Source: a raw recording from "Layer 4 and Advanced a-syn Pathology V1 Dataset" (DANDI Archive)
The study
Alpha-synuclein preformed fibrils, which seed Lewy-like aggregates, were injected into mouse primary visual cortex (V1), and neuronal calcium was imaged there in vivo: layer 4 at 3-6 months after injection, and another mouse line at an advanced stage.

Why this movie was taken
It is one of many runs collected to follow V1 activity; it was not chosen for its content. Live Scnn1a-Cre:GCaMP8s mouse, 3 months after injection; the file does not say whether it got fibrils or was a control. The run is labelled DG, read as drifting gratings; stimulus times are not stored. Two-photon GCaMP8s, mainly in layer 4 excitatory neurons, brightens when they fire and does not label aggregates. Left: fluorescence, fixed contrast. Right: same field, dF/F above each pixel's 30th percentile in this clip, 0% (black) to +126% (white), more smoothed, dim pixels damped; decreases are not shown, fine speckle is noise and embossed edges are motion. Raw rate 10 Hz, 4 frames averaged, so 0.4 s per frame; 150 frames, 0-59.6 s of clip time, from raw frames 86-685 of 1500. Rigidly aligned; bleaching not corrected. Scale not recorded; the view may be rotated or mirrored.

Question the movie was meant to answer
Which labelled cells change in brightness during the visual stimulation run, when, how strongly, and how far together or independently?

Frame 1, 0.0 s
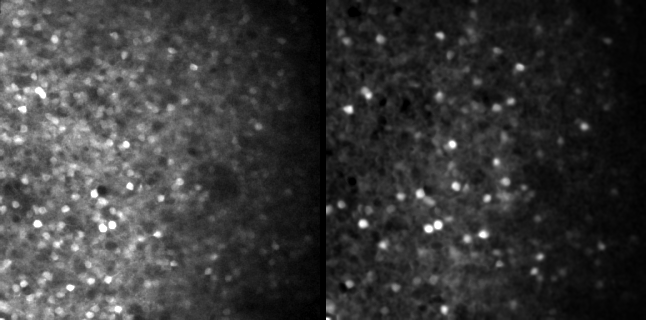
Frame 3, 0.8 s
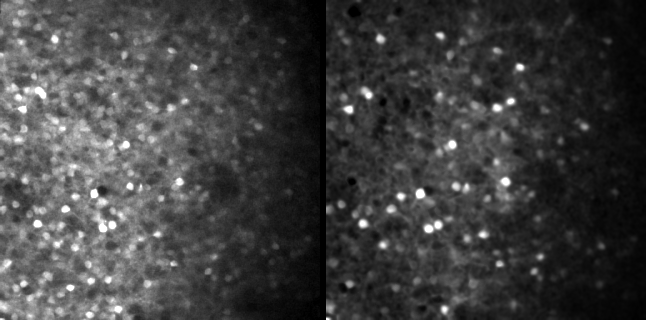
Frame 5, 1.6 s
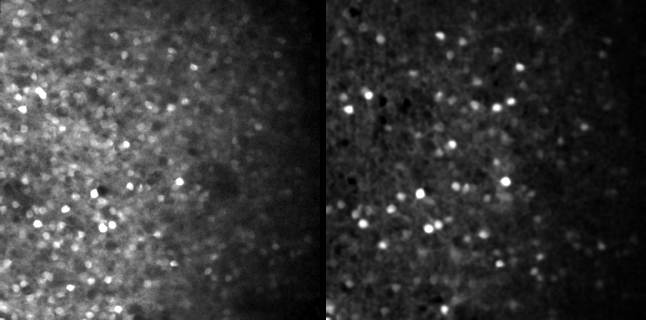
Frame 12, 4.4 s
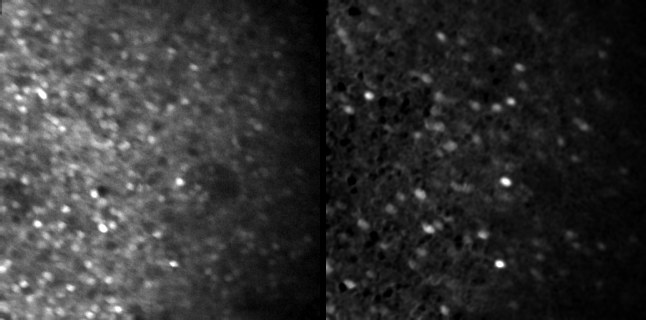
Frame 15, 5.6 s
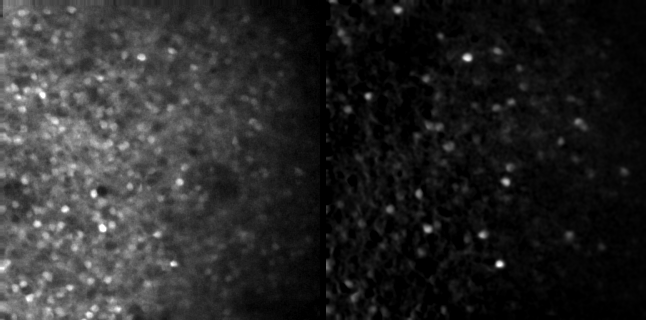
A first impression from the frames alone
Somata that are dark holes in the opening active state become persistently bright later. At 0-5.6 s a black round spot sits within the raised neuropil beside the brighter-side gap. The same position holds a raised soma at about 23-30 s and a clear, sustained one at 34-38 s, and it is raised again around 56 s. The upper-corner position is also black at 0.0 s and a bright soma by 9.6-13.6 s. So cells at or below their own baseline during the strongest shared activity are active when the network is sparse. This could be suppression followed by state-dependent firing, or a lasting focus change across the 4-21 s movements. The latter would mean part of the apparent replacement of the opening group is a change of imaged cells.

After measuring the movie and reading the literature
Dark early neurons depend on the baseline
Two brain cells that look like black holes at the start of the movie are present, and one is bright, in the original fluorescence; they look black because they were less active then than later, their reference level includes that later activity, and the tissue around them was glowing more.

The first reader saw black spots in the rise-above-baseline panel during the active opening and proposed suppressed neurons or changed focus. The cause cannot be settled here: there is no z-stack, running record or stimulus timing. The spots are there at both named sites, but they are not dark cells.

In fluorescence the gap-side cell is 2.5 times its surround from the first frames, in the same place and with nearly the same outline as later. After the shared activity ends it dims further, then climbs to the end of the clip. Its opening level is 15% above 6-9 s and 28% below 26-30 s. That is a slow brightening, not a dip locked to the shared state.

The upper-corner site is two touching cells. The left is active in the opening; the right is quiet, lights up at 9.2 s with its dendrites, and falls back near its opening level by 26-30 s. It is intermittent, not persistent. Both cells are bright again at 54-60 s, when many others are active.

Why black? The reference is each pixel's 30th percentile over this 60-s excerpt, and decreases are clipped. With a 10th-percentile reference both spots become positive, though still below their surround. Glowing neuropil is not enough: somata frozen at their reference would give no full-rule hole in 367. Both cells really were less bright than their clip reference, because they were more active later.

Suppression is not shown, nor fully excluded. Uncorrected, the corner cell's opening level equals its quiet level within about 2%; with standard neuropil subtraction it is 8-12% lower, and with stronger subtraction or removal of its neighbour's bleed 17-28% lower. Population counts share this dependence: 3 of 367 cells look suppressed at factor 0.7, none at 0.5 or less, 20 at 1.0. By contrast 227 of 367 are clearly raised. The test found 27 of 30 injected 20% dips.

Wholesale replacement of imaged cells is not seen: 0 of 303 soma patches lose their shape between the opening and 21-30 s. Their median correlation, 0.969, is below split-half, so a small axial shift remains possible and could feed the gap cell's ramp.

Hole-like cells occur in 5 of 5 other movies, 83 in all, of which 9 survive a lower baseline; motion was not excluded there. Negative deviations and baseline choice are known issues, and layer 4 state modulation is established. No paper for the dataset was found. What remains is two cells active at different times from most, and a reminder to read black spots against raw fluorescence.

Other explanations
1. True suppression in the shared state (about 12%, corner cell mainly). For: corner opening rank 0.05-0.16, and 8-12% below its quiet levels at factor 0.7, more with stronger correction or removal of neighbour bleed; gap 28% below 26-30 s. Against: no shortfall of the corner cell without correction; gap cell lower still at 4-9 s, after the shared state; both are bright again at 54-60 s, when many cells are active, so neither is restricted to the sparse state. Population: 3 of 367 somata are >10% below both 6-9 and 21-30 s at factor 0.7, neither named cell among them, but the count is 0 at <=0.5, 9 at 0.9 and 20 at 1.0. The test recovered 27 of 30 injected 20% dips; it would miss smaller ones.
2. Lasting focus change (about 8% as main cause; could contribute to the gap ramp). For: gap centroid moves 0.7 px; median patch correlation of opening with 21-30 s is 0.969 against 0.997-0.998 split-half, similar to a synthetic 20% mix (0.976). Against: 0 of 303 patches below 0.7; gap patch correlation 0.981 and area 41 against 38 px; dark-structure correlation 0.94-0.99. Activity also lowers these correlations, so a small axial shift is not excluded; wholesale cell replacement is not seen.
3. Movement blur (under 5%): holes are present across frames 1-9, before most movement.

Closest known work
Nearest: PMC7815594 (opened, passages): negative deviations from baseline occur in inhibited tonic neurons and are lost by non-negative methods. Same: a tonic bright cell and clipped decreases. Differs: inhibition is not shown here. What is left as new: nothing beyond these two example cells.
PMC8032960 (opened; abstract): choice of F0 method has a profound impact on interpretation; different preparation.
PMC8815790 (opened): background and neighbours contaminate soma traces, as at the corner pair; concerns false transients.
PMC5030095 (opened): V1 layer 4 neurons modulated by locomotion, dependent on context; no running record here.
PMC7318612 (opened): axial motion made synapses look inhibited; roughly 10-um somata change relatively little over a few microns.
PMC8643497 (opened): intrastriatal fibrils, layer 2/3 somatosensory hyperactivity; different question.

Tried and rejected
Frame duplication: none (smallest frame difference 3.37). Pure neuropil or dilution account of the black spots: rejected by the frozen-soma test, 0 of 367. Wholesale cell replacement: not seen. Widespread suppression: 1% of 367 somata anticorrelate with neuropil at p<0.05, below the 5% chance rate, and 81% correlate positively; opening rank median 0.91, none below 0.05. In a check, which used the top 15% of neuropil frames, all 3 main-movie holes were below 95% of their corrected quiet median (17 of 25 in the other five movies), a result for lower own signal, though none was below its 10th percentile. Could processing make it? Yes for the black appearance: percentile baseline, clipped decreases and the 60-s excerpt (raw frames 86-685 of 1500), which sets the baseline; a different excerpt would change it. Four-frame averaging cannot make multi-second changes. Gamma was inverted from 8-bit frames, so values are approximate.

